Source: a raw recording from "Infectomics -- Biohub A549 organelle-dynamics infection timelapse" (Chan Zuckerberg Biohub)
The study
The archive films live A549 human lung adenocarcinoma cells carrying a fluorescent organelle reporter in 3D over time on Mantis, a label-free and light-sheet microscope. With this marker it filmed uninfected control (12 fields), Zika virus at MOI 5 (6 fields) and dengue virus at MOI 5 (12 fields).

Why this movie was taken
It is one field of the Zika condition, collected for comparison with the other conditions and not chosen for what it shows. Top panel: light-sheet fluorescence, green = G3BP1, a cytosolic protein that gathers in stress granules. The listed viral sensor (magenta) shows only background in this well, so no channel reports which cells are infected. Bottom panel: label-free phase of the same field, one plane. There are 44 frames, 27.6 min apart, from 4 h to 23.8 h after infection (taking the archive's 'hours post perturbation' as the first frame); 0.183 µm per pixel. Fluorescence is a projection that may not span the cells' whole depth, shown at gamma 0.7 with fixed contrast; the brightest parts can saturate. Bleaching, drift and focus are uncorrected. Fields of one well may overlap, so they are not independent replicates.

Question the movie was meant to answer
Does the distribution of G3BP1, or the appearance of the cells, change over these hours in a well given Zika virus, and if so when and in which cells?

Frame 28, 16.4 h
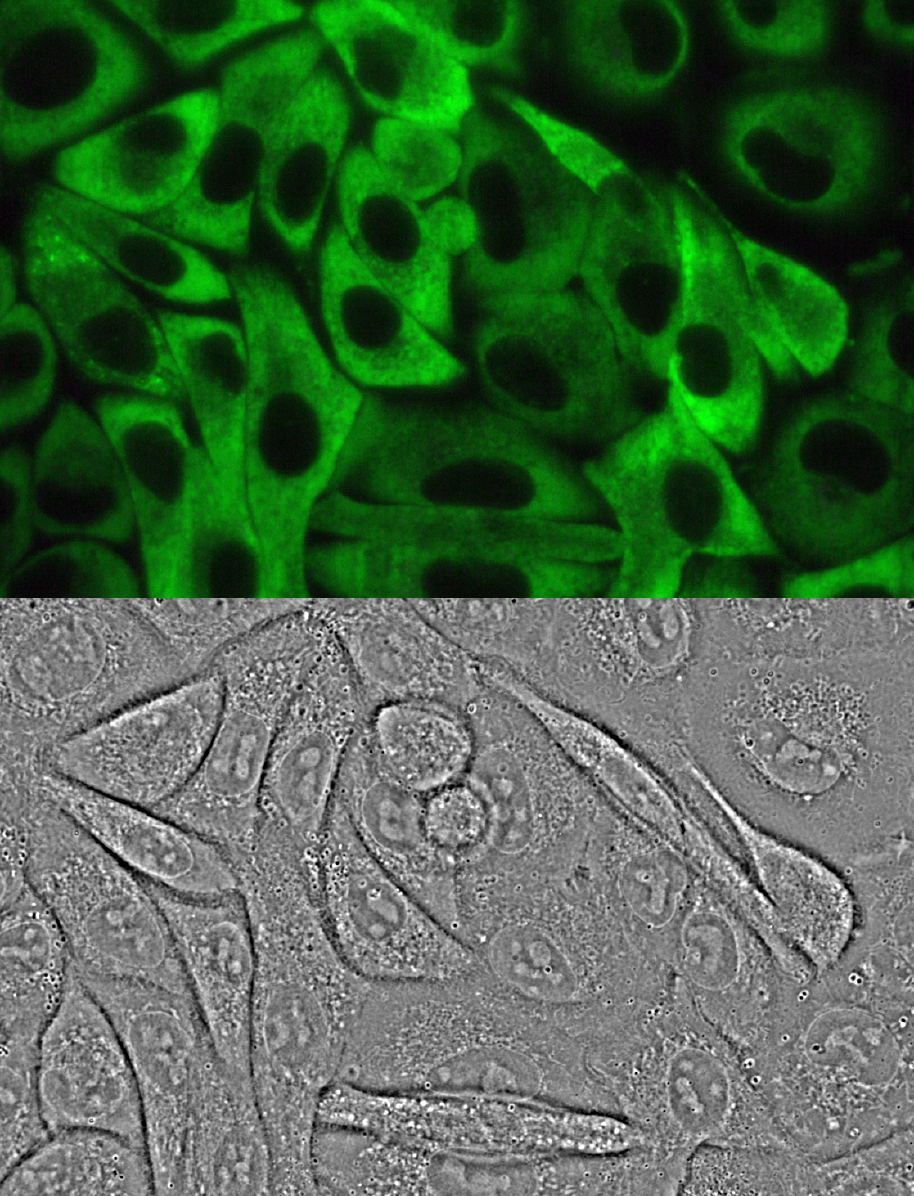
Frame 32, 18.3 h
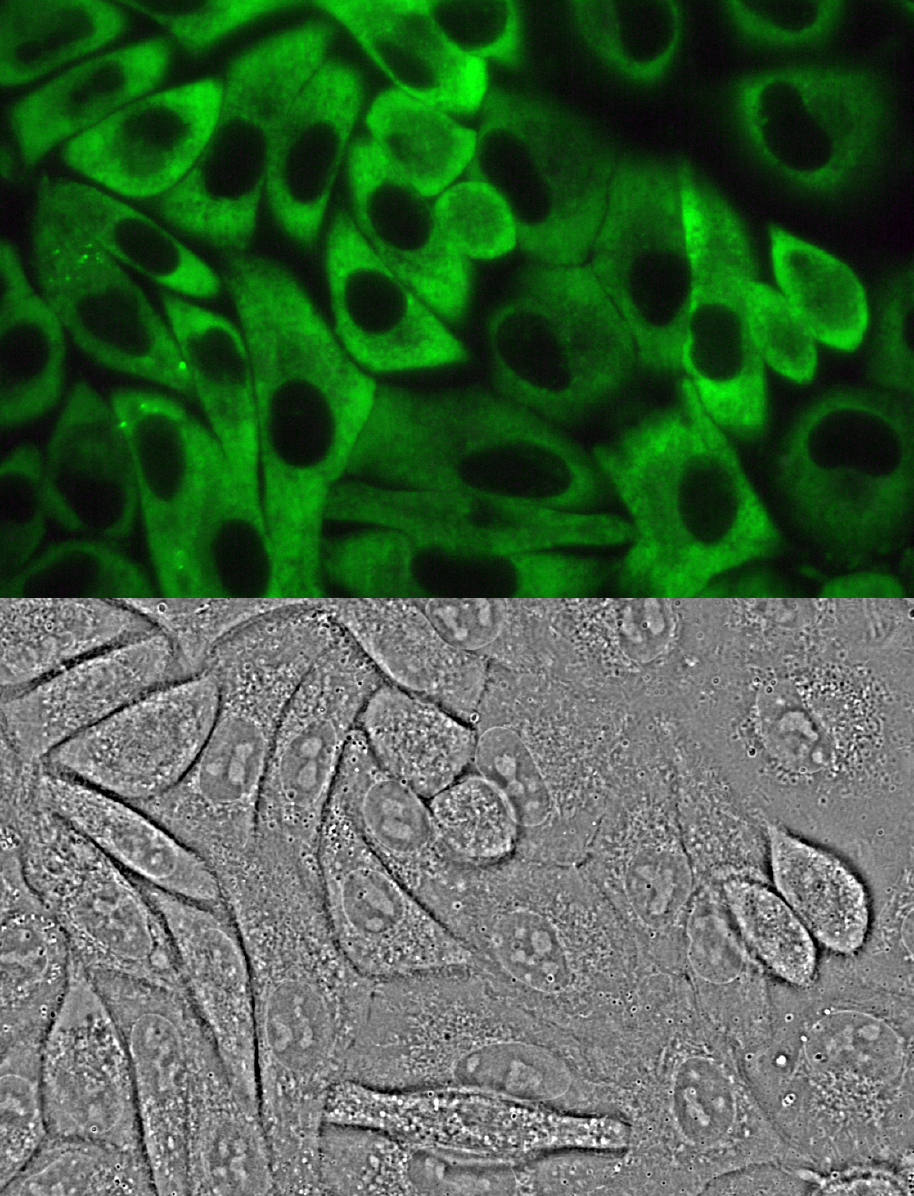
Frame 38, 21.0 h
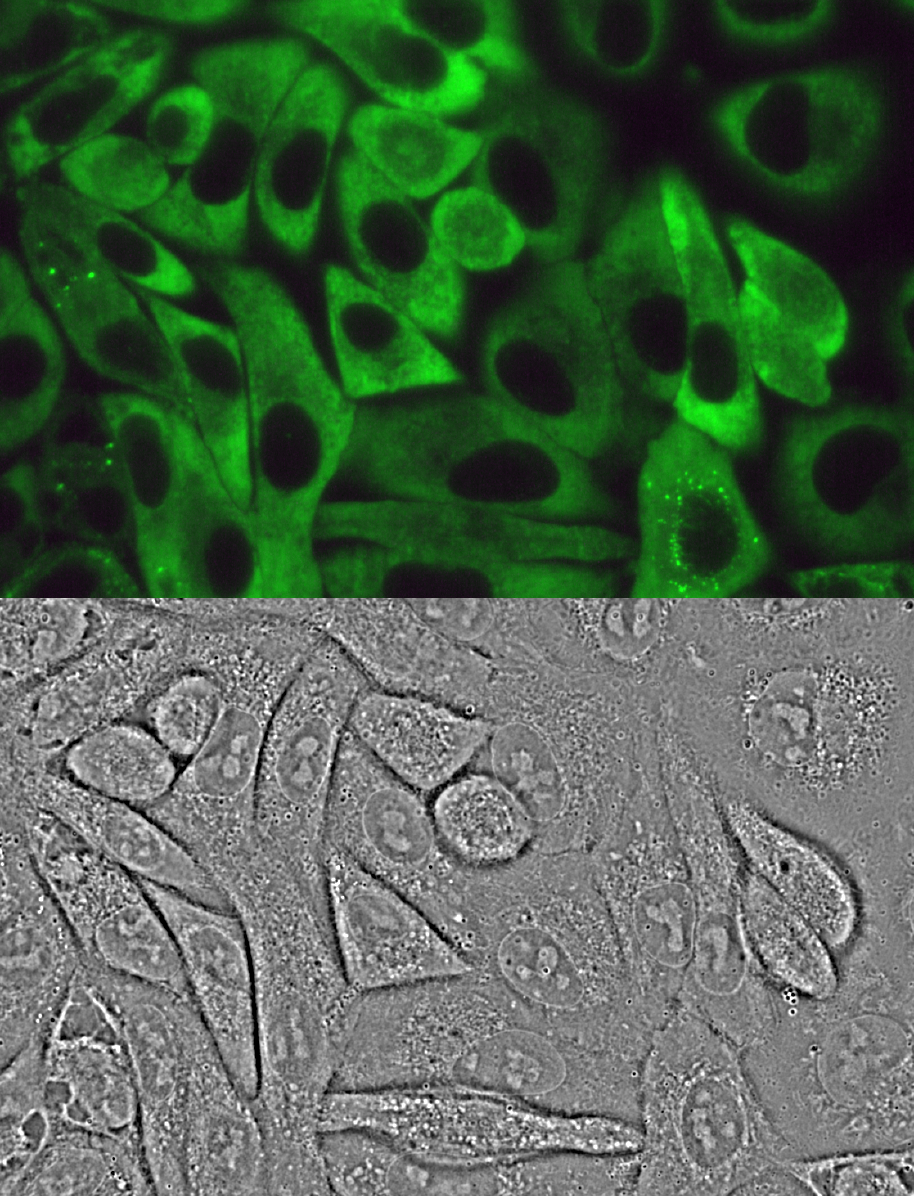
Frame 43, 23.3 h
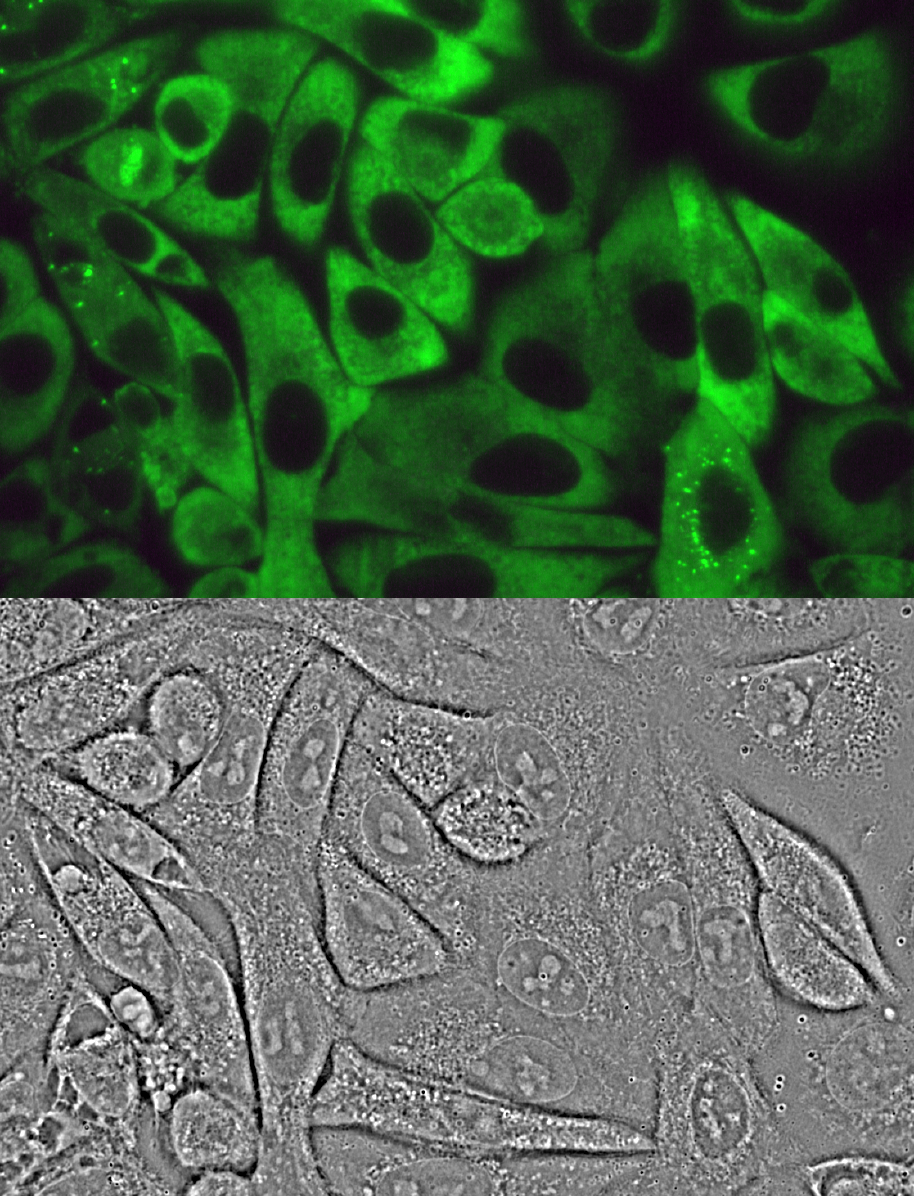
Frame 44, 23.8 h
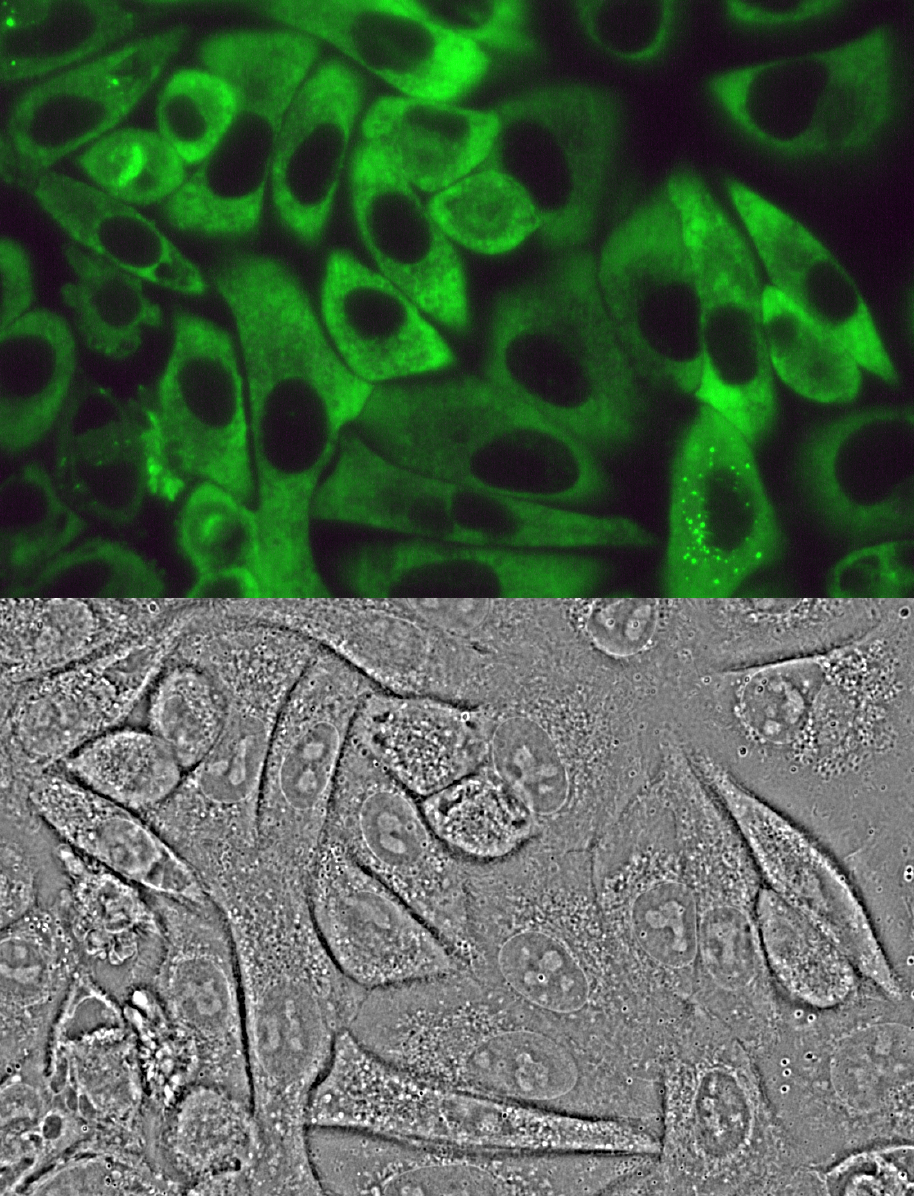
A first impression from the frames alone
A sister pair fails to respread or regain dark nuclear voids for about 7 h after division. Seen: both daughters are present by 16.4 h. Through 23.8 h they stay compact and refractile, and G3BP1 signal persists over the nuclear region, often as a ring or target around a small centre. Other daughters here (4.9, 7.7, 10.9, 12.3 and 13.7 h) regain clear voids within about one to two frames and usually flatten. The lower one of this pair becomes coarsely vesicular from about 23.3 h. Inference: either the pair sits on top of neighbours, so cytoplasm overlies the nucleus in the projection, or mitotic exit, adhesion or nuclear exclusion of G3BP1 is impaired, possibly by infection carried through mitosis. The mother had the same haze from 11.8 to 15.1 h, so the trait may have been present before division. The notes describe the haze and the vesicles but not this long post-mitotic failure.

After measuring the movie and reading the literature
Perched daughter cells look unspread; controls do too
One pair of sister cells in a Zika-treated well stayed compact for about seven hours after dividing, but one uninfected pair stayed compact for about 19 hours, and the haze over the nuclei is probably, though not provenly, due to tall cells whose nuclei lie outside the imaged depth.

What cannot be shown comes first. The test that would settle the nuclear haze, single planes of the z-stack or a DNA marker, is unavailable. A substitute, comparing phase granularity over the cell centre with haze, agreed in 4 of 10 cells but ran the wrong way in both daughters at issue, and it did not reliably recognise flat neighbours' nuclei. So the cause given here is an inference.

What is seen is one pair. A cell in the Zika-treated well divides at about 16 h and its two daughters remain compact, or only partly spread, until filming stops 7.4 h after they separate. It is 1 of about 13 divisions visible in the movie. G3BP1 stays visible over the nuclear area: median 0.33 of the cell's bright level in the upper daughter and 0.48 in the lower, against 0.04-0.10 in flat neighbours.

Two parts of the claim fail. The upper daughter partly flattens and part of its nuclear area darkens from about frame 40. And the haze starts before mitosis: the mother's ratio rises from about 0.1 to 0.25-0.44 between frames 16 and 24, so it is not a consequence of failed mitotic exit.

Compact shape does not need virus. In one of three uninfected movies, a cell that divides at frame 3 leaves two daughters that stay compact for about 19 h, 1 of about 6 divisions counted there. Haze also occurs without virus: two single compact control cells had medians of 0.27 and 0.28 over 34 and 43 frames. But 188 frames of five control cells never exceeded 0.39, while the lower daughter never fell below 0.43. For that one cell the controls do not match the strength of the haze.

Geometry remains the likeliest reading. The lower daughter's rim crosses a neighbour's in-focus nucleus while its own is not seen. In the control pair, the void is present when the nucleus is visible in phase and hazy when it is not. Two elongated cells in the main movie lose their dark nuclei on retracting and regain them on flattening. The projection, which may not span the cells' depth, could therefore produce the haze; it could not produce the compact shape, which phase shows independently.

A role for infection is untested: no channel marks it, there is one well per condition, and no respreading rate was compared. Vesicles in both daughters appear only in the last two frames. Death of progeny after division is known in Zika-infected neural progenitors (PMC5180086), a different cell type with other defects. No paper accompanies the record. What is left as new is a description of one pair.

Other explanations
Zika-impaired respreading or adhesion (about 12%). Test needed: time to respread for every division in matched control and Zika fields, with an infection marker; only an informal count was possible. For: Zika-treated well, late vesicles in both daughters. Against: one control pair stayed compact about 19 h and another control pair, division not filmed, had a hazy member for several hours from the first frame.
Real loss of nuclear exclusion of G3BP1 (about 8%). Test needed: single planes. For: the lower daughter's haze exceeds all control frames measured, and the texture test failed in this pair. Against: the haze began hours before mitosis, the mother divided, the upper sister partly clears; round control cells show weaker haze (medians 0.27 and 0.28).
Failed mitotic exit (about 2%): the haze began in interphase, before division; no DNA marker.
Pre-lethal state, virus-related or not (about 3% as the whole cause): vesicles appear only at the last two frames and do not explain the earlier shape.
Saturation or display (under 1%): at most 1.6% saturated; clean voids beside the pair.

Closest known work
Nearest opened: PMC5180086 (opened, passages): Zika-infected neural progenitors show multipolar spindles, lagging chromosomes, micronuclei and progeny death after division. Same: abnormal fate of progeny in a Zika culture. Differs: cell type, DNA marker, infection shown; no long-compact daughters in the passages read.
PMC7614879 (opened, passages): Ras in MCF10A speeds post-mitotic respreading; loss of substrate adhesion mimics its effects. Same: respreading depends on adhesion. Differs: no virus, faster not slower.
PMC10165398 (not opened, abstract): partial loss of adhesion rounds interphase cells.
PMC6613768 (not opened, abstract): Zika changes the distribution of stress-granule proteins.
PMC9555206 (not opened, abstract): vacuoles in Zika-infected neural progenitors.
Left as new: only the description of this one pair; no new biology is established.

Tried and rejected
First ROIs missed the rim and inflated the ratio; replaced. Phase-texture proxy for nuclear focus: mixed, opposite in the target daughters, poor positive control. Division count by eye: too few and unblinded for a rate. Saturation rejected. Dengue could not be opened. My first version put geometry at 85% and called the control evidence stronger than it is for the haze; lowered.

